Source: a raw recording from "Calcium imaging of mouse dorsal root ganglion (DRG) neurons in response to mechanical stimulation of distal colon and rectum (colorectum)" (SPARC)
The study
Colorectum, spinal nerves and T12 to S1 DRGs are removed together and kept in warm Krebs solution. The colorectum is stimulated mechanically (distension, mucosal shear), then chemically, while DRG neurons are imaged, to characterise colorectal afferents and map their locations among ganglia.

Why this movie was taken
It is one of many recordings, not chosen for what it shows. It films the live L1 ganglion of a female mouse (25.1 weeks, saline group), still connected to the colorectum. VGLUT2 sensory neurons express GCaMP6f (brighter when calcium rises). The stimulus, inferred from the file name, is probably graded distension (15 to 60 mmHg); onset times are not recorded. Top: widefield fluorescence, reduced in size. Bottom: same field, aligned, each spot's rise over baseline relative to its surroundings (black none, white 4%), lightly smoothed in space and time. It hides field-wide changes; movement, focus shifts or debris can light it up, and rings or crescents are probably dust. There are 175 frames, one in 12 of 2100, without time stamps, so brief events may be missed; complete recordings in the series last about 30 to 35 s. Scale unknown.

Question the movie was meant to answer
Do any neurons in this ganglion change calcium during the recording, and if so where and when?

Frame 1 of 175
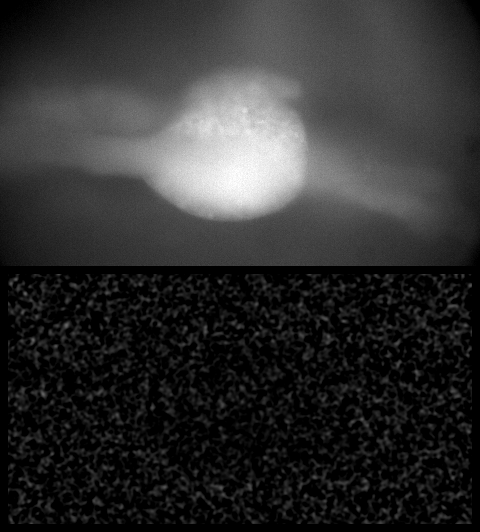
The L1 ganglion houses the cell bodies of sensory neurons, and it appears here as a swelling along a nerve trunk, with axon bundles leaving both sides. Each neuron is pseudounipolar: one branch runs out to the body, the other to the spinal cord. From other work, a minority of L1 neurons supply the mouse colorectum through the lumbar splanchnic nerves. Distension of the gut wall should open mechanically gated channels in their stretch-sensitive endings, and spikes then travel to the ganglion. Where spikes invade a soma, voltage-gated calcium channels let calcium in and GCaMP6f brightens, so the experiment reads out in the soma what happened far away in the gut. Most L1 neurons serve other targets such as skin and muscle, so at most a sparse set should respond.

At this moment no neuron stands out as active. Rounded somata are resolved in a band across the upper ganglion, but their glow is resting GCaMP6f fluorescence, which depends on expression and depth as well as calcium. The lower ganglion is a blur of overlapping and out-of-focus cells, where a responder would be harder to isolate. The rise map shows only fine speckle, no stronger over the ganglion than outside it, so this is noise.

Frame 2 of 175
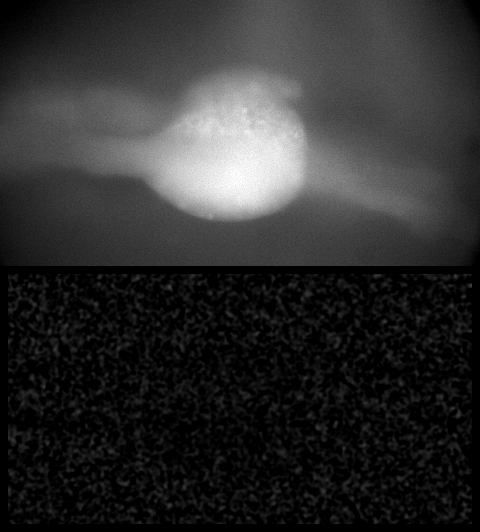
The ganglion's neurons stay at rest over this interval: the resolved somata in the upper band keep the same glow, and the rise map holds only faint speckle that rearranges from one frame to the next and is no stronger over the ganglion than over the bath. A firing afferent should instead light a soma-sized patch that stays in place, because GCaMP6f takes some hundreds of milliseconds to dim after a burst and somatic calcium is often cleared more slowly still.

The two frames are probably only about 0.2 s apart, if this recording has the usual length, so the quiet says little about the cells' responsiveness. Most likely the gut has not yet been stretched enough to drive afferents with somata here, though the onset is unknown. Sparse firing could also go unseen, since one or two spikes may add too little calcium to clear the noise, especially in the blurred lower ganglion.

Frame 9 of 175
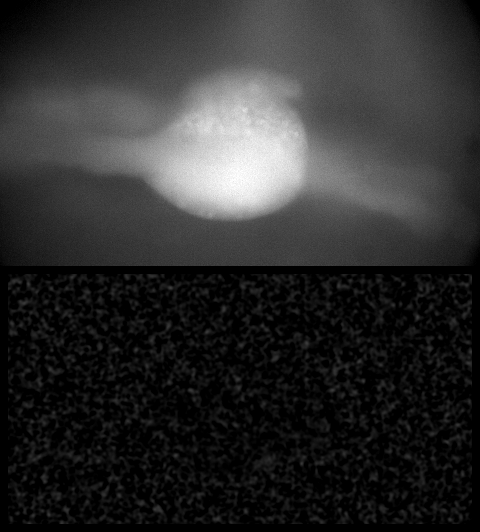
One neuron, or a small cluster, in the lower ganglion may be starting to take up calcium, though the evidence is still weak. A faint, diffuse patch emerges in the rise map near the ganglion's lower margin, on the side of the descending nerve trunk, and it holds its place over the last few frames while the surrounding speckle rearranges. It is broader than the sharply resolved somata, as expected if a deep or out-of-focus soma were brightening beneath scattering tissue. Its rise is barely above the noise, and temporal smoothing can make a chance fluctuation last, so only further growth in the same place would establish a response.

If real, the slow, small rise would fit a few spikes adding calcium faster than the soma clears it. Whether gut stretch or spontaneous firing would be driving it cannot be told without an onset time. The resolved somata of the upper band remain at rest.

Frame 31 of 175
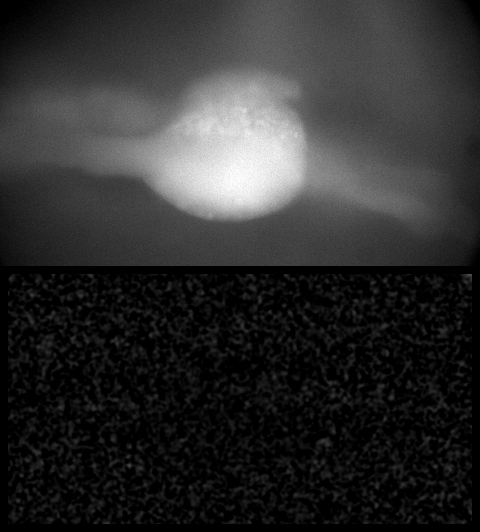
The possible responder near the lower margin did not go on firing. Its patch in the rise map strengthened in the same place, was clearest around frame 16, and had sunk back into the speckle by frame 20, though the raw image shows the glow falling to baseline only near frame 27. The rise is about 1% of the local glow and is spread over a region roughly three times as wide as a resolved soma. If the recording has the usual length, it lasted about two and a half seconds at half height, climbing and fading gradually. That would fit a train of spikes in a deep neuron, or in a few neighbours, with calcium then pumped out or sequestered as GCaMP6f released it. A sustained stretch response is less likely, though adaptation remains possible. The resolved somata keep the same sharpness, which argues against a general focus drift, but the peak is so small that it remains a candidate.

A smaller, fainter spot now sits where the descending trunk leaves the ganglion. It may be an edge effect and needs to persist. No resolved upper-band neuron shows a distinct calcium rise.

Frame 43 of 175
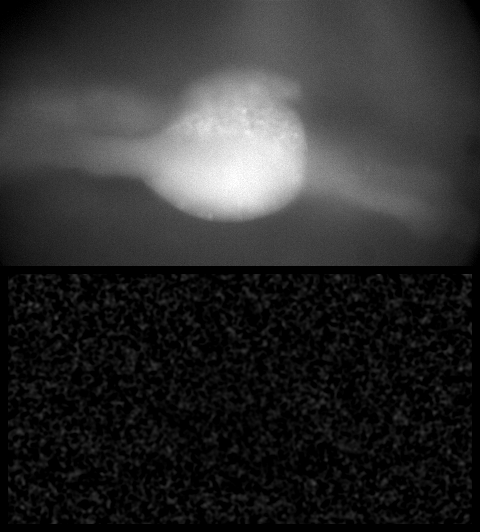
The ganglion's neurons remain at rest, with no soma showing a calcium rise that lasts. The small spot where the descending trunk leaves the ganglion has not persisted, so it does not support a firing neuron. A very faint crescent now lies slightly farther out, over the trunk's axons. A soma cannot change position, and the shape is more like drifting dust or a slight shift of the trunk than calcium entering a cell body.

The earlier candidate near the lower margin has not brightened again. If it was a real burst, it has not been repeated in the roughly two seconds since the last note (assuming the usual recording length), which weakens the case for a sustained or regularly firing stretch afferent.

The resolved upper-band somata keep their resting glow. Either the gut is not yet stretched enough, or few of the visible cells supply it; the quiet cannot separate these.

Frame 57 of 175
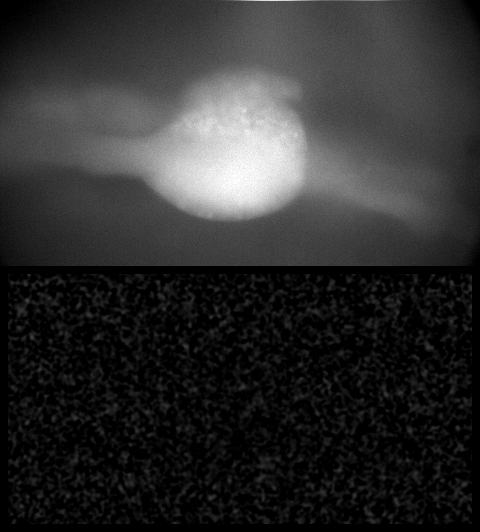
The candidate neuron, or small cluster, in the lower ganglion on the descending trunk's side is probably taking up calcium again. A diffuse patch emerges from the noise in the same place as before, building from about frame 49. It is clearest near frame 55 and is already sinking back now; it is again a gradual rise of just under 1%. Its return about seven seconds after the first peak, if the recording has the usual length, strengthens the case for a real cell, since random noise seldom favours one spot twice.

Two brief, small rises would fit intermittent bursts, with calcium cleared between them, better than steady firing. The drive could be gut contractions, distension or spontaneous activity. The resolved somata keep their sharpness, so a shared focus drift is unlikely, although a local movement of deeper tissue could still imitate this. The upper-band somata stay at rest, apart from a flicker near frame 56 at one soma close to the middle of the band, too small to separate from noise.

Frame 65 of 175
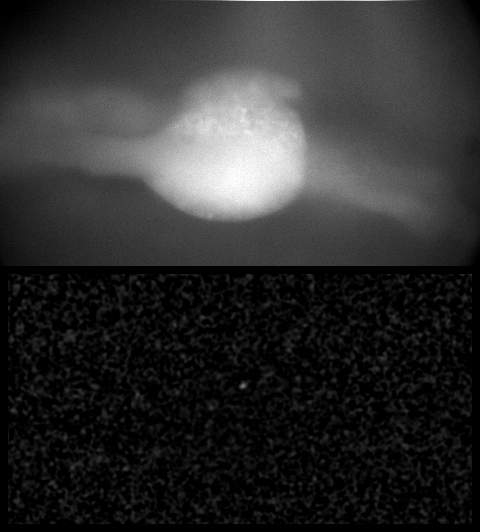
One neuron in the upper band has now taken up calcium, the first convincing response of the recording. A compact, soma-sized spot in the rise map lines up with a resolved cell body near the middle of the band, which also looks brighter in the raw image, by nearly 3% against its surroundings. It was lost in the speckle at frame 62, present by frame 64 and stays in place, so it rose within roughly half a second to a second if the recording has the usual length. That speed fits a burst of spikes opening voltage-gated calcium channels in the soma faster than calcium is cleared.

A focus shift should disturb many cell edges, but the other somata keep their sharpness and show no comparable rise, which favours firing in one cell. Such sparse activation would suit a colorectal afferent reaching its distension threshold, although spontaneous firing remains possible without an onset time. The lower-ganglion candidate has sunk into the speckle.

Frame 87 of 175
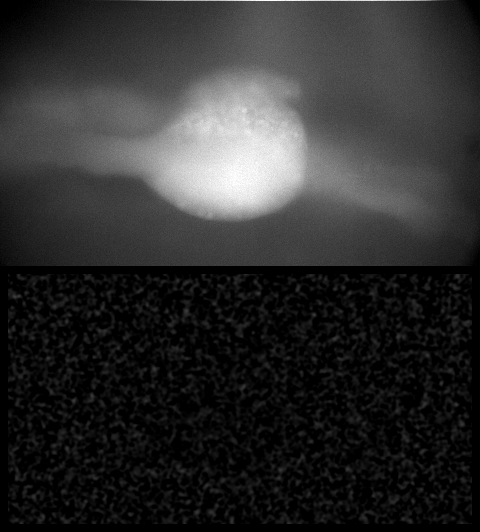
The upper-band neuron stopped firing and cleared its calcium. Its spot in the rise map had dimmed to a trace by frame 69 and was lost in the speckle by frame 72, while its soma in the raw image also fell back toward its neighbours' glow. If the recording has the usual length, that decay took about a second. Such a fall fits the end of a short burst: the voltage-gated channels close, pumps and internal stores remove calcium, and GCaMP6f releases what it had bound. A fast rise and slower, smooth fall in one fixed soma, with the other somata unchanged in sharpness, makes real activity the best reading.

The same soma then brightened again, weakly and briefly, around frames 80 to 84, at about half the first rise, so it was probably firing in intermittent bursts. A slowly adapting afferent under held distension would be expected to keep its calcium raised, so a rapidly adapting response, brief gut contractions or spontaneous firing is more likely; splanchnic muscular afferents are in fact known to adapt faster than pelvic ones (PMC6288476). No other neuron, including the lower-ganglion candidate, shows a lasting rise.

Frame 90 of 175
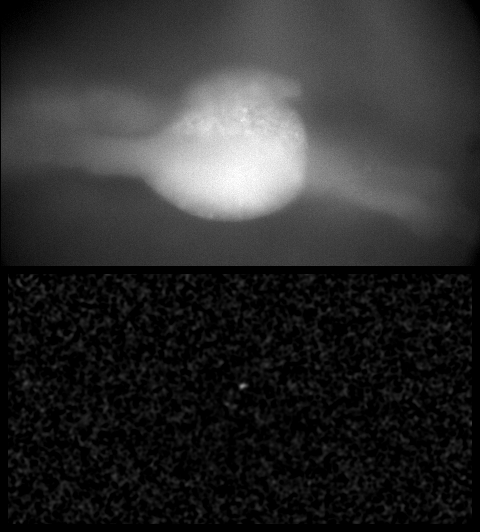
The upper-band neuron near the middle of the band is taking up calcium again: the spot lies on the same soma that fired around frame 65. Its spot in the rise map is at most a trace at frame 87, clear by frame 88 and stronger through frame 90, all in one place over a bright, resolved cell body, and the rise is now larger than the first. If the recording has the usual length, calcium has built up for about half a second, which fits a new burst, or continuing spikes, adding calcium faster than the soma clears it.

A second strong rise in one cell about five seconds after the first, with a weak one between them, makes a single response to one stretch less likely. Repeated gut contractions, a further distension step or intermittent spontaneous firing could each drive it. The ganglion shifts by much less than a soma's width, and such a compact rise favours activity over movement. A much fainter patch toward the lower ganglion, just below this soma, could be a second cell but must persist.

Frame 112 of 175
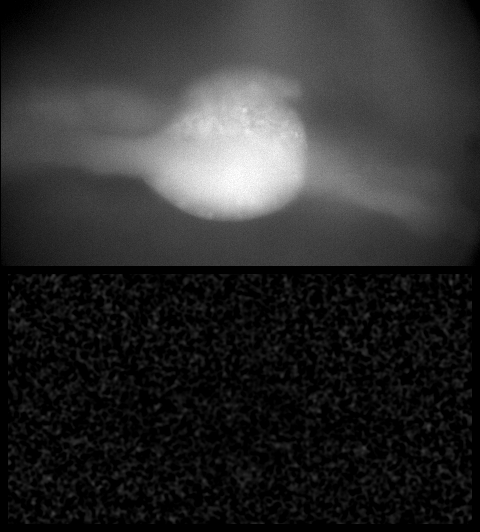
A second upper-band neuron has fired a short burst, just as the first one was clearing its calcium. The first cell's spot in the rise map was already dim by frame 94 and only a trace by 97, with a faint remainder to about frame 105. From frame 94 a new soma-sized spot grew in the band closer to the descending trunk. It peaked near frame 99, held its place and was gone by about frame 106, so calcium stayed raised for roughly two seconds at the usual recording length, falling with a time constant near one second.

A shared focus shift should not light two separate places one after the other. The new spot lies near the ganglion's margin, where small movements can mimic a rise, but the soma brightens by nearly 5% in the raw image, more than the first cell did, while the neighbouring margin does not change. If both are afferents, the offset could reflect different thresholds or receptive fields; independent spontaneous firing fits equally well. The diffuse lower-ganglion candidate also rose weakly a third time near frame 95, about seven seconds after its second rise. The faint patch below the first cell did not persist, and since about frame 106 no neuron shows sustained activity.

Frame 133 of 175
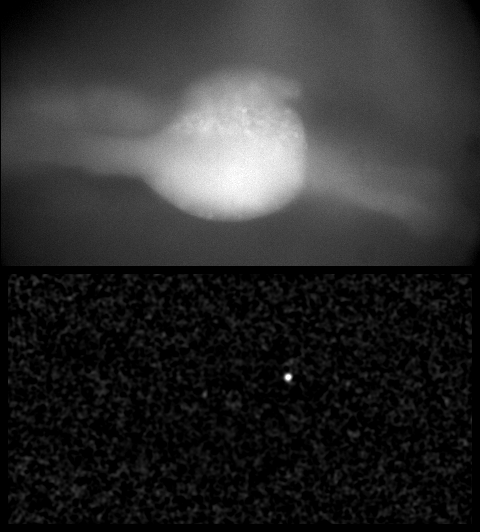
The upper-band neuron on the descending trunk's side, the same soma that fired around frame 99, is now firing strongly and for longer than any cell so far. Its spot in the rise map is weak but in place from about frame 115, still faint at 119 and 123, distinct by frame 125, little changed to 129 and brighter again now. At the usual recording length, a small rise lasting about two seconds came before a jump within half a second, and calcium has since stayed high for over a second. A low start, a hold and a second climb fit continuing spikes at a rising rate, or successive bursts, that add calcium faster than the soma clears it.

The display saturates at 4%, but in the raw image the soma has brightened by about 9% against its surroundings, roughly twice its first burst, and out-of-focus glow dilutes even that. Neighbouring somata show no comparable change, which argues against a focus shift. A stretch afferent recruited more strongly by a higher distension step would behave this way, but so would spontaneous firing. The first neuron remains quiet.

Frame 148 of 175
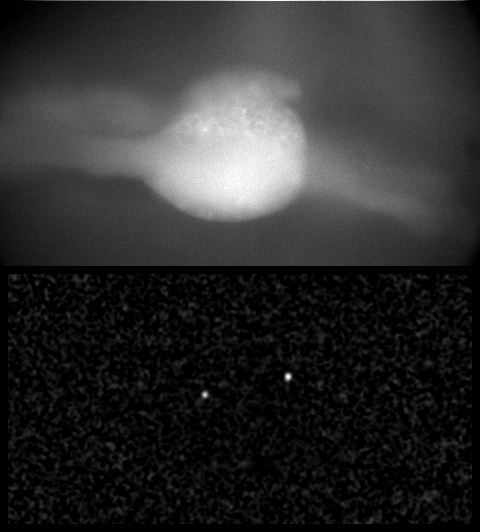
A second neuron has joined the one near the descending trunk, so two separated upper-band cells now hold raised calcium together. The recruit lies along the band's lower edge, toward the opposite trunk, well away from the first neuron's place near the middle. Its rise map signal is only a trace at frames 133 and 135, clear by 138, strongest around 142 to 145 and slightly lower now, over a soma that also brightens by about 4 to 5% in the raw image. Faint crescents nearby at 135 and 138 suggest slight movement, but they faded while this spot grew, which favours activity.

The trunk-side cell went on climbing behind the saturated display: in the raw image it dipped near frame 138, peaked at about 12% near 142 and has since lost roughly 40% of that, though it is still the stronger signal. Its calcium has been high for about four seconds at the usual recording length, while the earlier bursts cleared in about a second, so it probably kept firing, with a further burst near frame 140. Overlapping, sustained signals with staggered onsets would suit afferents with different thresholds under a held distension, but coincident spontaneous firing remains possible.

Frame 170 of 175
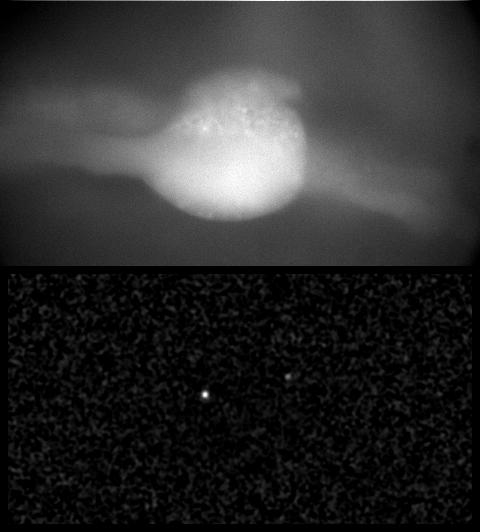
The two active upper-band neurons now diverge: the trunk-side cell is losing calcium while the later recruit, toward the opposite trunk, gains it. The trunk-side signal halved between frames 151 and 157, rebounded a little at 160 and again at 166, and is now weak but still above the speckle. Counted from its peak near frame 142, the fall has a time constant of about two seconds at the usual recording length, against about one second after its own first burst. The rebounds, about a second apart, suggest that the cell kept firing in weaker bursts rather than stopping at once, though slow clearance of a large calcium load would also stretch the decay. The recruit dipped near 152, recovered by 157 to 163, dipped again near 166 and is strongest now, so its calcium has stayed raised for about six seconds, which suggests repeated bursts or continued spiking.

Opposite trends argue against a shared focus change, and the trunk-side rebound at 166 coincides with a dip in the recruit. If one distension drives both, the first afferent may be adapting while the second keeps responding; independent spontaneous firing remains possible. No third neuron has joined them.

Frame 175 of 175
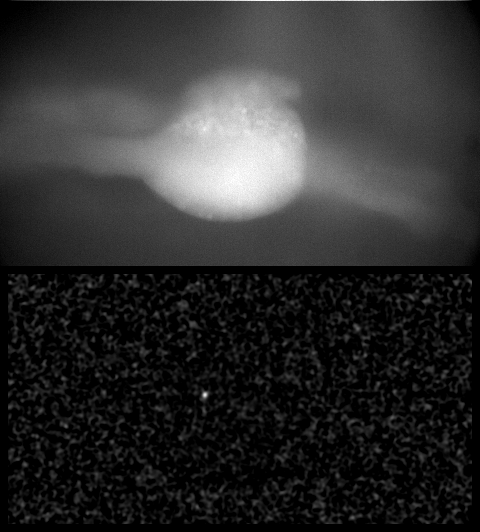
The trunk-side neuron has now lost most of its calcium, while the recruit toward the opposite trunk still holds its own. The first cell's signal fades from weak at frame 170 to a trace by 173 and is hard to tell from the coarser speckle at 175, although its soma in the raw image is still about 2% brighter than before it fired; its firing has probably stopped or become sparse. The recruit is slightly dimmer than at its peak near frame 171, but the drop is no larger than its earlier dips, so slowing cannot be told from another fluctuation. It remains the only distinct signal in the map, raised for about seven seconds at the usual recording length, and the recording ends before its calcium returns to baseline. The speckle is coarser in the last frame, probably because smoothing has fewer frames to average there, so its faint new spots are not responses.

Across the recording, three upper-band neurons responded: one near the middle in brief bursts, the trunk-side cell with one brief burst and then a long rise, and the late recruit with a sustained one. The lower-ganglion candidate rose weakly three times and stays unconfirmed. Such sparse activity suits a few colorectal afferents, but without onset times spontaneous firing cannot be excluded.

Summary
L1 sensory neurons send one branch to the body and one to the spinal cord. In the known pathway, gut stretch opens mechanically gated channels in colorectal endings, and spikes reaching the soma let calcium in, brightening GCaMP6f. Here most cells stayed at rest. Times assume a recording of 30 to 35 s.

A diffuse, probably deep candidate in the lower ganglion rose weakly around frames 16 (3 s), 55 (10 s) and 95 (17 s). An upper-band neuron near the middle brightened at frame 64 (12 s) and cleared by frame 72. The same soma rose weakly at 80 to 84 and strongly from frame 88 (16 s), with only a trace left by 97. A trunk-side cell gave a brief rise at frames 94 to 105. The same soma rose again, weakly from about frame 115 and steeply from 124 (23 s), saturated the map, peaked near 142 and had lost most of its calcium by 175. A neuron toward the opposite trunk was clear from frame 138 (25 s) and still raised at the end, suggesting continued spiking.

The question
Yes: three upper-band neurons changed calcium. The movie answers where and when only partly. The late pair is the strongest evidence: the trunk-side spot at frame 133, and the opposite-side spot, a trace at 133 and distinct at 175 over a brighter resolved soma. Frames 1, 31 and 87 lack both. Both also brighten in the raw image, by up to about 12% and 5 to 6% against their surroundings, though the trunk-side soma is hard to see by eye. Frames 64 to 69 and 88 to 94 show the middle neuron, at about 3 to 4%. The resolved somata kept their sharpness and moved by much less than a soma's width, so focus or movement does not explain these rises. The lower-ganglion patch, about 1%, is less certain. Without onset times, distension cannot be established as the cause, and the map would miss brief or field-wide changes.

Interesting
1. The middle neuron gave brief strong rises about five seconds apart, while the late pair held calcium for several seconds. The trunk-side cell did both: its first burst cleared in about a second, its later, larger rise over several. One cell type per pattern is therefore too simple; stimulus strength, firing rate or calcium load could set the duration. The five-second spacing resembles the 5 s pressure steps this kind of preparation has used (PMC6513768), but may be chance. Another recording from this ganglion, at a different focal plane, shows one cell with four brief bursts and no sustained signal. I am fairly sure of the durations, unsure of the cause. Repeated pressure steps with a synchronised pressure trace, and patch recording of the same somata, would test it.

2. The late pair overlapped but diverged, one falling in steps as the other gained calcium around frames 152 to 170. This argues against shared movement and could reflect different adaptation or receptive fields; independent spontaneous firing is equally possible. I am fairly sure of the divergence. Unstimulated recordings, local probing of the gut and retrograde tracing from it would separate these.

3. The lower-ganglion patch appeared three times in the same place, about seven seconds apart and weaker by the third. It could be a deep neuron or small cluster firing intermittently, possibly tied to gut contractions, or local movement of deep tissue. I am fairly sure that it recurs, unsure what it is. Two-photon imaging with a calcium-insensitive reference fluorophore, before and after blocking gut motility or spikes, would test it.

